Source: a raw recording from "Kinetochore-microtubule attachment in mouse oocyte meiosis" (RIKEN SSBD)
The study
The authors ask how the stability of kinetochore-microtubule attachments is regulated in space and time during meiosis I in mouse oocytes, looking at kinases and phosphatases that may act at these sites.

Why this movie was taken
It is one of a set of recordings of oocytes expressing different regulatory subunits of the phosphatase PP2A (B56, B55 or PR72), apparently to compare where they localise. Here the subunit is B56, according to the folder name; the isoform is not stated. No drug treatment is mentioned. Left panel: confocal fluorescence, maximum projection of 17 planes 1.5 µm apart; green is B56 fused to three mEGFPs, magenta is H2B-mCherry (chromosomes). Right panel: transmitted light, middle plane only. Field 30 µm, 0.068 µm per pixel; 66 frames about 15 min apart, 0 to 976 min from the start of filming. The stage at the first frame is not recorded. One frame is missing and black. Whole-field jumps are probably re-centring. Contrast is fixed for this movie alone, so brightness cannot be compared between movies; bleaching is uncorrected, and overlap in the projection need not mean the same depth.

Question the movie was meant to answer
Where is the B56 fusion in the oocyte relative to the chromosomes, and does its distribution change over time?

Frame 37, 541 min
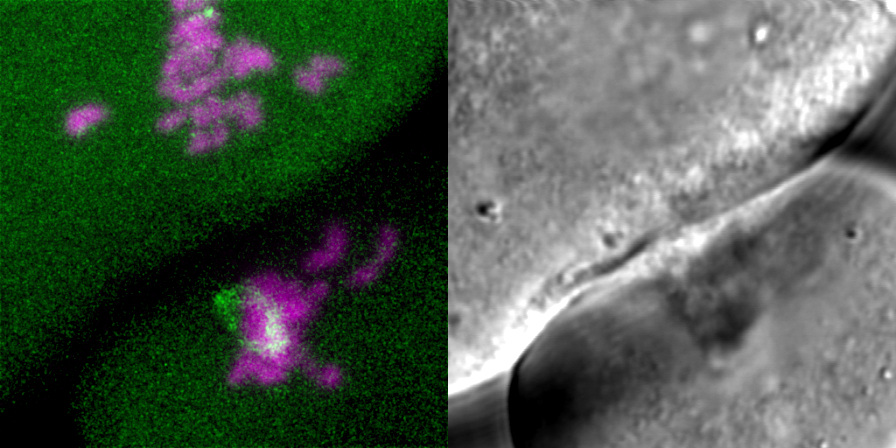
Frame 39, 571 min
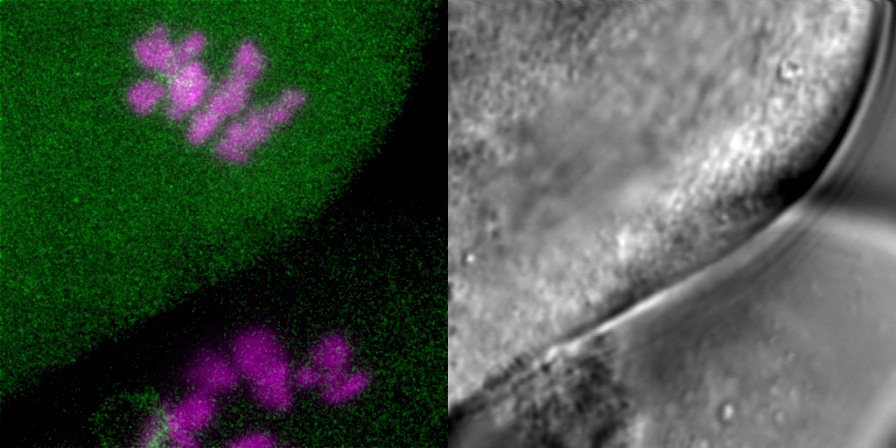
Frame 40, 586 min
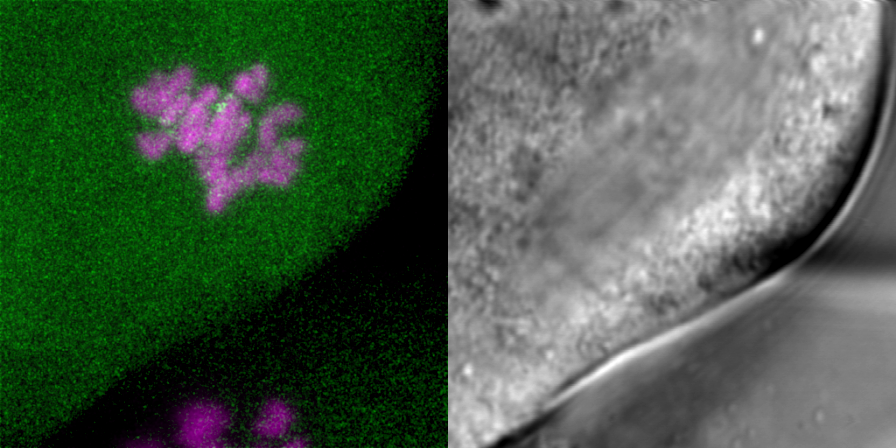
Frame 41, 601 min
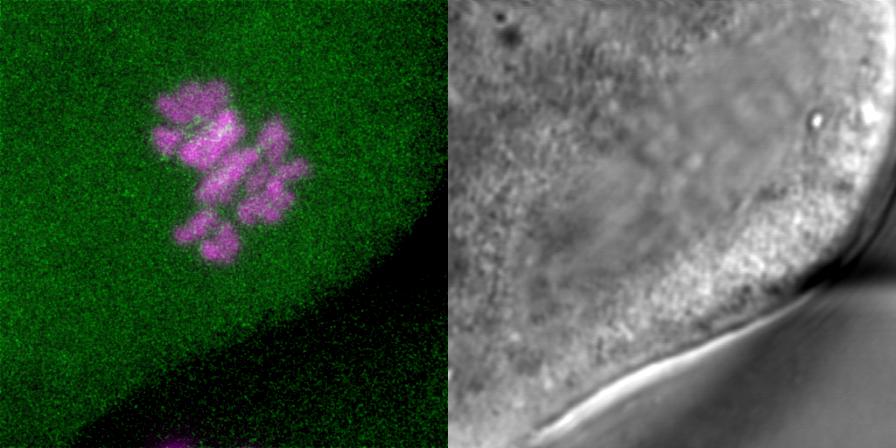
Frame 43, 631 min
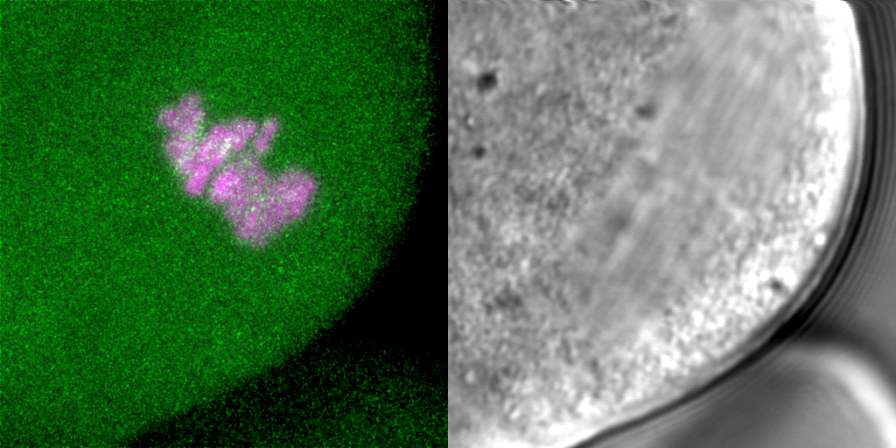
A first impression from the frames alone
B56 loads progressively on meiosis II dyads, far more than on meiosis I bivalents, and not on the sister set in the polar body. Seen: B56 over the oocyte's dyads is nearly level with cytoplasm at 511 min, about 15% above it at 601 min, about 40% at 721 min, then 30 to 50%, with many local foci. Meiosis I bivalents show only a few specks, peaking at 330 min, and polar body chromosomes at 571 min show no excess. The ratio uses cytoplasm in the same frame, so total expression rising alone does not give it. Known: BubR1 and shugoshin recruit PP2A-B56 to kinetochores and centromeres. Inference: binding sites or their modification may increase slowly after anaphase I, over hours rather than at spindle assembly, and may depend on the oocyte's reactivated Cdk1, which the polar body may lack. Slow maturation of the fusion or saturation of a competing site could mimic this.

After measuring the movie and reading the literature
A phosphatase builds up on egg chromosomes
In two of four mouse eggs made with the same-named construct, a glowing phosphatase subunit built up on the chromosomes for hours after the first division, well above its earlier level, and in one of those two it was seen to load, leave and load again; the other two eggs showed little or none of this.

PP2A-B56 is a phosphatase that stabilises chromosome-spindle attachments and, with shugoshin, protects cohesion. The first reader saw B56 build up on meiosis II dyads far beyond its level on meiosis I bivalents. No inert fusion, receptor marker, Cdk1 readout or single planes exist here, so the cause is untested; what follows is localisation.

The rise is real in the main movie. Over bivalents mean green was within cytoplasmic noise, with specks near 330 min. Over dyads the ratio climbed from about 1.10 at 511 min to 1.25 at 601 and 1.62 at 721 min, then levelled off. An unknown black level makes the percentages unreliable.

It occurs clearly in 2 of 4 B56 oocytes (L7, L21). L17 is marginal and L20 negative. Free fusion hiding saturable sites, or different unstated isoforms, could explain this; the data cannot decide. One B55 and one PR72 oocyte show no excess.

L21, with low background, is most informative. Foci at bivalent ends grow through meiosis I, vanish at anaphase I, and return to about six times the meiosis I peak. This load-reset-reload sequence is measured in 1 of 4 oocytes, because L7 had no measurable meiosis I loading to lose. Early in L21's meiosis II the rise occurs without more cytoplasmic B56, and total chromosome signal rises too, so neither expression nor compaction alone explains it. In L7 the cytoplasm also brightens, so expression may contribute there.

The polar-body contrast holds through frame 40 once a bright green body is masked, but the polar body is dim, looks degenerate and leaves view before the oocyte loads fully. Absence of Cdk1 there is not shown.

Green is unrelated to H2B in meiosis I and correlates at about 0.4-0.6 later in meiosis II in L7 and L21. This hints at a wider pool, for which a mitotic scaffold is a precedent. Several measures go against a meiosis II-specific pool: in L21 spreading starts in late meiosis I, in L7 it does not grow, in L21 the correlation later falls, and L17 lacks it. Crowded plates in a maximum projection could imitate it. Projection is a poor explanation for the rise itself, because other movies projected in the same way lack it.

The record's abstract reports Cdk1-timed, BubR1-dependent B56 recruitment in meiosis I; the nearest paper opened, a review, repeats this. The source paper could not be opened. I found no live meiosis II time course in the searches made. Conservatively, known timed loading may run again, and longer, in metaphase II arrest.

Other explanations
1) Expression history or slow holoenzyme assembly after injection: for, hours-long rise and rising L7 cytoplasm (far cytoplasm about 14-16 at MI frames 20-23, 28-36 at frames 49-65); against, L21 clears at anaphase I and reloads with flat cytoplasm at first. About 25% as a major contributor; not excluded in L7.
2) Saturable sites hidden by bright free fusion: L21 with the lowest displayed cytoplasm is strongest, L17/L20 weak. About 45% for the difference between oocytes; contrast is per movie so absolute levels are untested.
3) Different B56 isoforms in the four movies (isoform not stated): about 35% for the same difference; untested.
4) Compaction, projection or mCherry bleed-through: about 7%. Against: B55, PR72, L17, L20 lack the rise with comparable displayed H2B, and L7 polar-body chromosomes lack green excess through frame 40. Red gain is also per movie, so this is not a strict bleed-through control.
5) Polar body lacks Cdk1: untested. Its own B56 is dimmer (about 5-8 against 17-29 over chromosomes, frames 35-38), it looks degenerate, and it leaves view early. The L20 polar body is no test because the L20 oocyte is itself negative.
6) Bleaching or focus: bleaching would lower late signal; about 2%.

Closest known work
Nearest opened: PMC7072534 (passages read), review: phosphorylated BubR1 and PP2A-B56 accumulate at kinetochores through metaphase I. Same: progressive timed loading. Left as new: a live MII time course (2 of 4 oocytes), larger than MI, with clearing between the divisions (1 of 4).
PMC12436617 (passages read): Sgo2-recruited PP2A-B56 protects cohesin in MI; pericentromeric cohesin not robustly protected in metaphase II. Functional, no B56 time course in passages read.
PMC8967304 (passages read): PP2A immunostaining at MII centromeres; PP2A expression falls with post-ovulatory ageing. Same place; fixed, longer ageing, no MI comparison in passages read.
PMC8013787 (passages read): live Sgol2 between sister kinetochores of MII dyads; a receptor, not B56.
PMC8629431 (passages read): SGOL2-PP2A protection across MI/MII; no B56 time course in passages read.
PMC4703885 (passages read): Cdk1 promotes PP2A-B56 binding to RepoMan, a chromosome scaffold, in mitotic cells.
PMC6398977 (search abstract only): B56 isoforms divide between centromere (Sgo2) and kinetochore (BubR1).

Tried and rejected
A shifted-mask null returned no output and was replaced by block-minus-surround nulls. Noise-slope calibration between movies depends too much on clipping and projection to compare absolute amounts. The L20 polar body was rejected as a control because the L20 oocyte is itself unlabelled. Apparent polar-body excess at frames 35-39 in a check is the bright green body at the junction and was masked. L21 frame 32 merges polar-body material and was not used. The earlier wording that the signal cleared and reloaded in two of four eggs was withdrawn: clearing is measurable only in L21. A chromosome-wide pool specific to MII was downgraded because spreading begins in late MI in L21.

